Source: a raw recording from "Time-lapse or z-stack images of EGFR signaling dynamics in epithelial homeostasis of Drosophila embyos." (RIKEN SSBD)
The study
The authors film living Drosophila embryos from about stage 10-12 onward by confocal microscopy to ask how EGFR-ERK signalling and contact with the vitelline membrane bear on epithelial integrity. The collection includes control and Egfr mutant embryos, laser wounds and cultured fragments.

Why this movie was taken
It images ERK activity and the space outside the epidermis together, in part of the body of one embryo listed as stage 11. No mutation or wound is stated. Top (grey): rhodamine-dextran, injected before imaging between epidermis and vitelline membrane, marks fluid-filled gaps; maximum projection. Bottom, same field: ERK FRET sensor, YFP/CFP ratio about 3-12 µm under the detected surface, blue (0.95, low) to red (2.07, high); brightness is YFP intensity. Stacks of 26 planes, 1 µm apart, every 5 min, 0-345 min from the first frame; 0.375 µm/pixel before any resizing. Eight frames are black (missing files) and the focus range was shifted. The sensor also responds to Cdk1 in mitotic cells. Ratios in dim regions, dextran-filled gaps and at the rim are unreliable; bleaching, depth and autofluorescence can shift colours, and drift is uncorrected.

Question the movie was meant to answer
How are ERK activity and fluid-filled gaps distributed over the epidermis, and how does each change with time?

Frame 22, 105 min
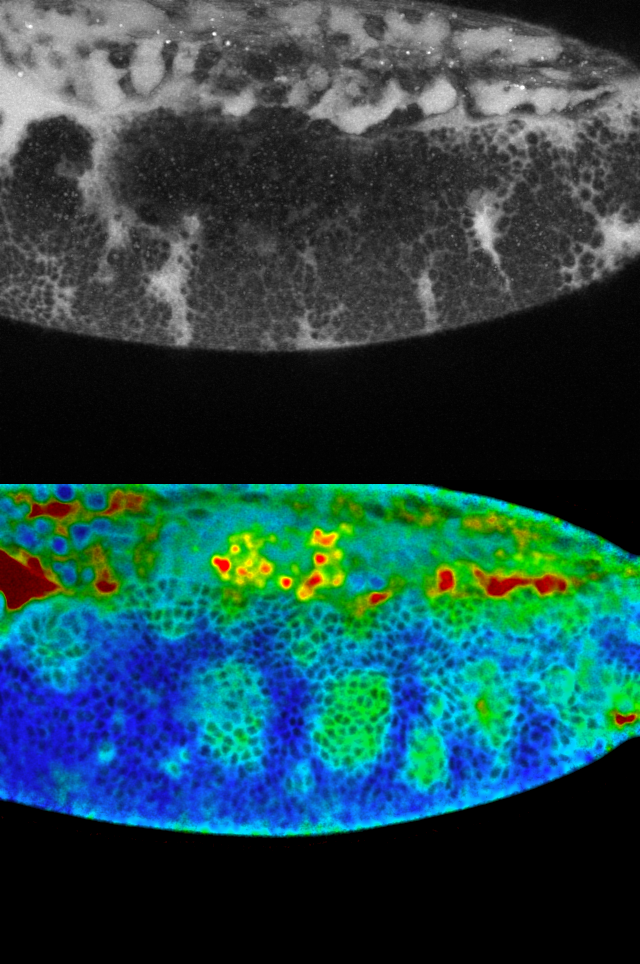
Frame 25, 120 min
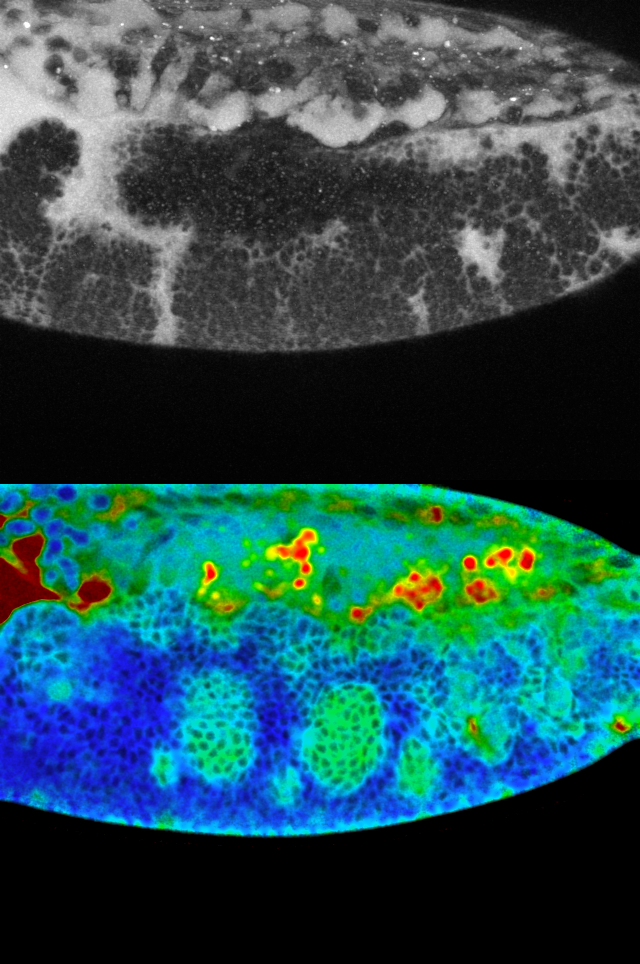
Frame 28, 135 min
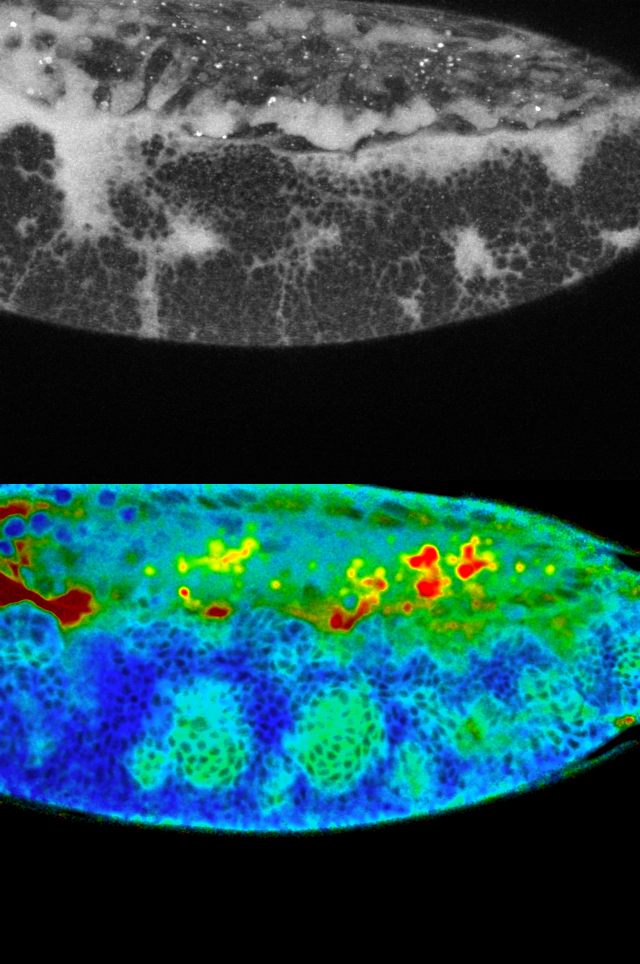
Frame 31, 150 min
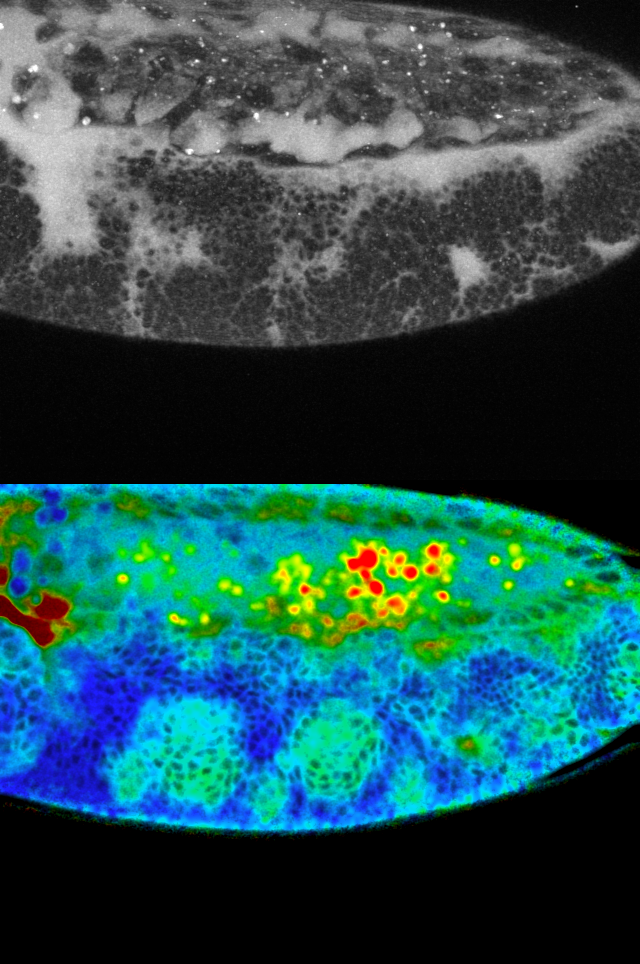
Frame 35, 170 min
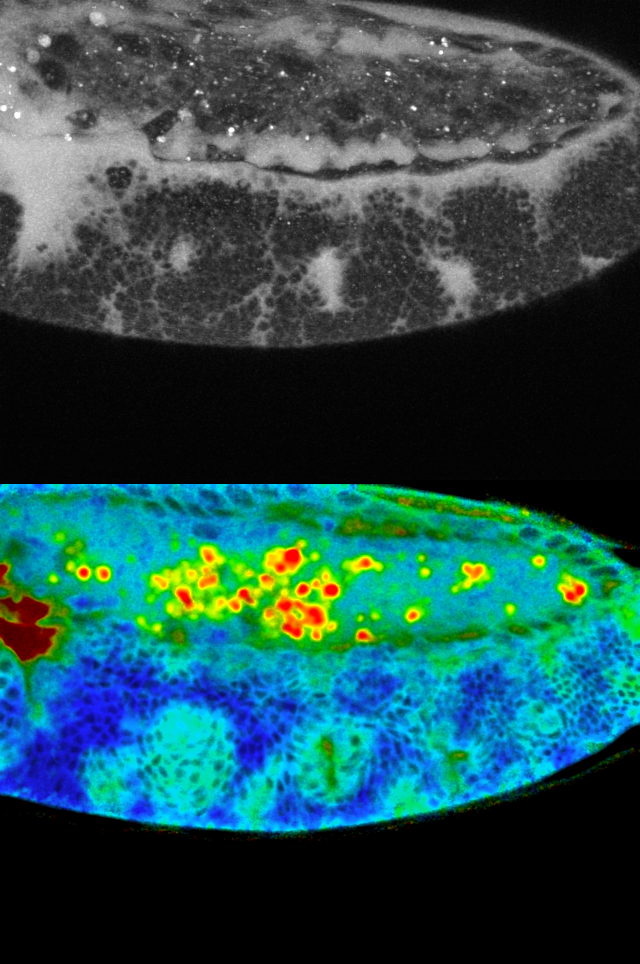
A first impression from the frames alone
Fluid grooves shift register: early lines run between the ERK ovals, later lines run through their pits. Seen: at about 105-175 min, dextran-filled lines reach the ventral side mainly between neighbouring ERK ovals, on either side of the developing pits. By 195-215 min these lines fade. At 245-265 min the continuous grooves instead run through the pits, with little fluid midway between them. The epidermis therefore seems to lose membrane contact along one set of borders and then along another set offset by part of a segment. Known: Drosophila embryos form transient parasegmental grooves before lasting segmental ones. Inferred: the fluid records that switch live, with the tracheal pits seeding or marking the second set. The notes describe the grooves but not this change of register.

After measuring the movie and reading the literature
Temporary body grooves give way to permanent ones
In one living fly embryo, injected dye first collects in lines roughly midway between the developing breathing-tube pits; those lines fade and new ones appear roughly in line with the pits, which fits the textbook change from temporary to permanent segment grooves.

The decisive tests are missing: there is no engrailed or wingless marker to name the borders, tracheal invagination was not blocked, and cells were tracked in only one embryo.

The flank of a fly embryo is marked out twice, first by shallow grooves at parasegment borders and later by lasting grooves at segment borders. The question was whether this movie shows that exchange or one set of grooves sliding.

The observation holds in the main movie. Fluid lines about 125 pixels apart are present from the start. At 115-155 min they lie 0.52-0.63 of the way between neighbouring ERK ovals, the tracheal placodes, in 6 of 6 values from two intervals; at 175 min the spread is wider. Pits open within the ovals while lines remain about 60 pixels away. All three lines then fade, between about 165 and 215 min.

To separate fading from sliding, I followed sensor-brightness texture, independent of the dye. In 2 of 3 lines, the tissue stayed anterior to the pit while its fluid signal fell close to or below background. Of three late grooves tracked backwards, two reach ovals or pits at 145 min; the third misses its likely pit by about 30 pixels. Tissue between the first two late grooves traces back to beside early line 3.

Some measurements point the other way. Line 1 leaves a faint trace to 235 min. Signal at line 2's tissue rises above background again at 245-255 min, and its gap to the pit narrows from 66 to 37 pixels, roughly as the segment shortens. Correlations are weak in the last frames. In the second movie early lines lie between pits in 3 of 3 intervals, but at 0.57-0.79, and one new groove sits slightly anterior of its pit. It was not tracked.

Projection hides depth, and averaging can shift oblique lines. Neither readily creates two sets visible together in unaveraged frames.

The best explanation is ordinary: transient parasegmental grooves are replaced by segmental ones. That assignment is inferred. The nearest paper opened states the replacement outright for arthropods, and another gives the same order and stages in Drosophila. The source paper labels pits and segmental grooves in this movie's figure, without the exchange in the passages read. What is left as new is a live view relative to the pits in one embryo.

That pits seed the later grooves is untested. Two anterior pits lengthen into grooves, but at least two posterior grooves extend from the amnioserosa margin, and shared positional cues would give the same alignment.

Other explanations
1) Early lines slide into the pits as segments shorten, about 8%. For: period falls from about 127 to 87 px, and the gap from line-2 tissue to pit 2 narrows from 66 to 37 px with signal above background in frames 50-52. Against: the narrowing is close to the shortening of the segment itself, line and pit coexist 60 px apart, and signal was at or below background in 6 of 6 frames from 43 to 49.
2) Focus shift, bleaching, projection or averaging, about 4%. For: dextran dims, focus was shifted, and band averaging can blur oblique lines and move peaks. Against: both sets are visible in unaveraged frames, coexist, and fade relative to local background.
3) Gaps above dividing cells, about 2%. Reported in the source paper; against: regular lines lasting over an hour.
4) Both sets at one compartment border, about 3%: the offset argues against it, but no marker tests it.

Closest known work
Nearest: PMC4255022 (opened): in arthropods each groove in a parasegmental position, anterior to engrailed, is replaced by a new groove in a segmental position, posterior to it. Same: the replacement. Differs: stated from earlier work in an onychophoran paper; no live dye imaging, no tracheal pits.
PMC5964650 (opened): transient shallow parasegmental grooves from mid-stage 10 through stage 11; deep Hedgehog-dependent segmental folds from stage 12 at the posterior engrailed edge. Same organism and order; no register measured against pits in the passages read.
PMC8918137 (opened): Drosophila forms both segmental and transient parasegmental grooves, the latter anterior to engrailed.
PMC10108703 (opened): source; pits and segmental grooves in dextran, no register change in the passages read.
PMC2882433 (opened): groove cells at the segment border, later stage.
PMC6231689 (opened): EGFR ligands on either side of the segment boundary; nothing on this groove change in the passages read.
Larsen 2003 and 2008, Mulinari and Hacker 2009, and Martinez-Arias and Lawrence 1985 are cited there and were not opened.
Left as new: only a live dye view of the exchange relative to tracheal pits, in one tracked embryo; no new principle.

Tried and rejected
The third early-line track after frame 44 was discarded: it jumped onto the neighbouring pit. The first early-line track after frame 46 was lost (correlation near zero). The dense back-tracking grid is noisy across frames 51-54, and start points 190, 210 and 270-290 jumped, so it is supporting evidence only. ERK ratio inside pits and grooves was not used, being unreliable in dextran-filled gaps. Small ERK patches coinciding with early lines were noted but not pursued. Groove depth was dropped as evidence because the projection cannot show it. Searches for a paper placing tracheal pits relative to both sets of grooves gave nothing usable. Tracking in the second movie and a tracker round-trip control were not run.

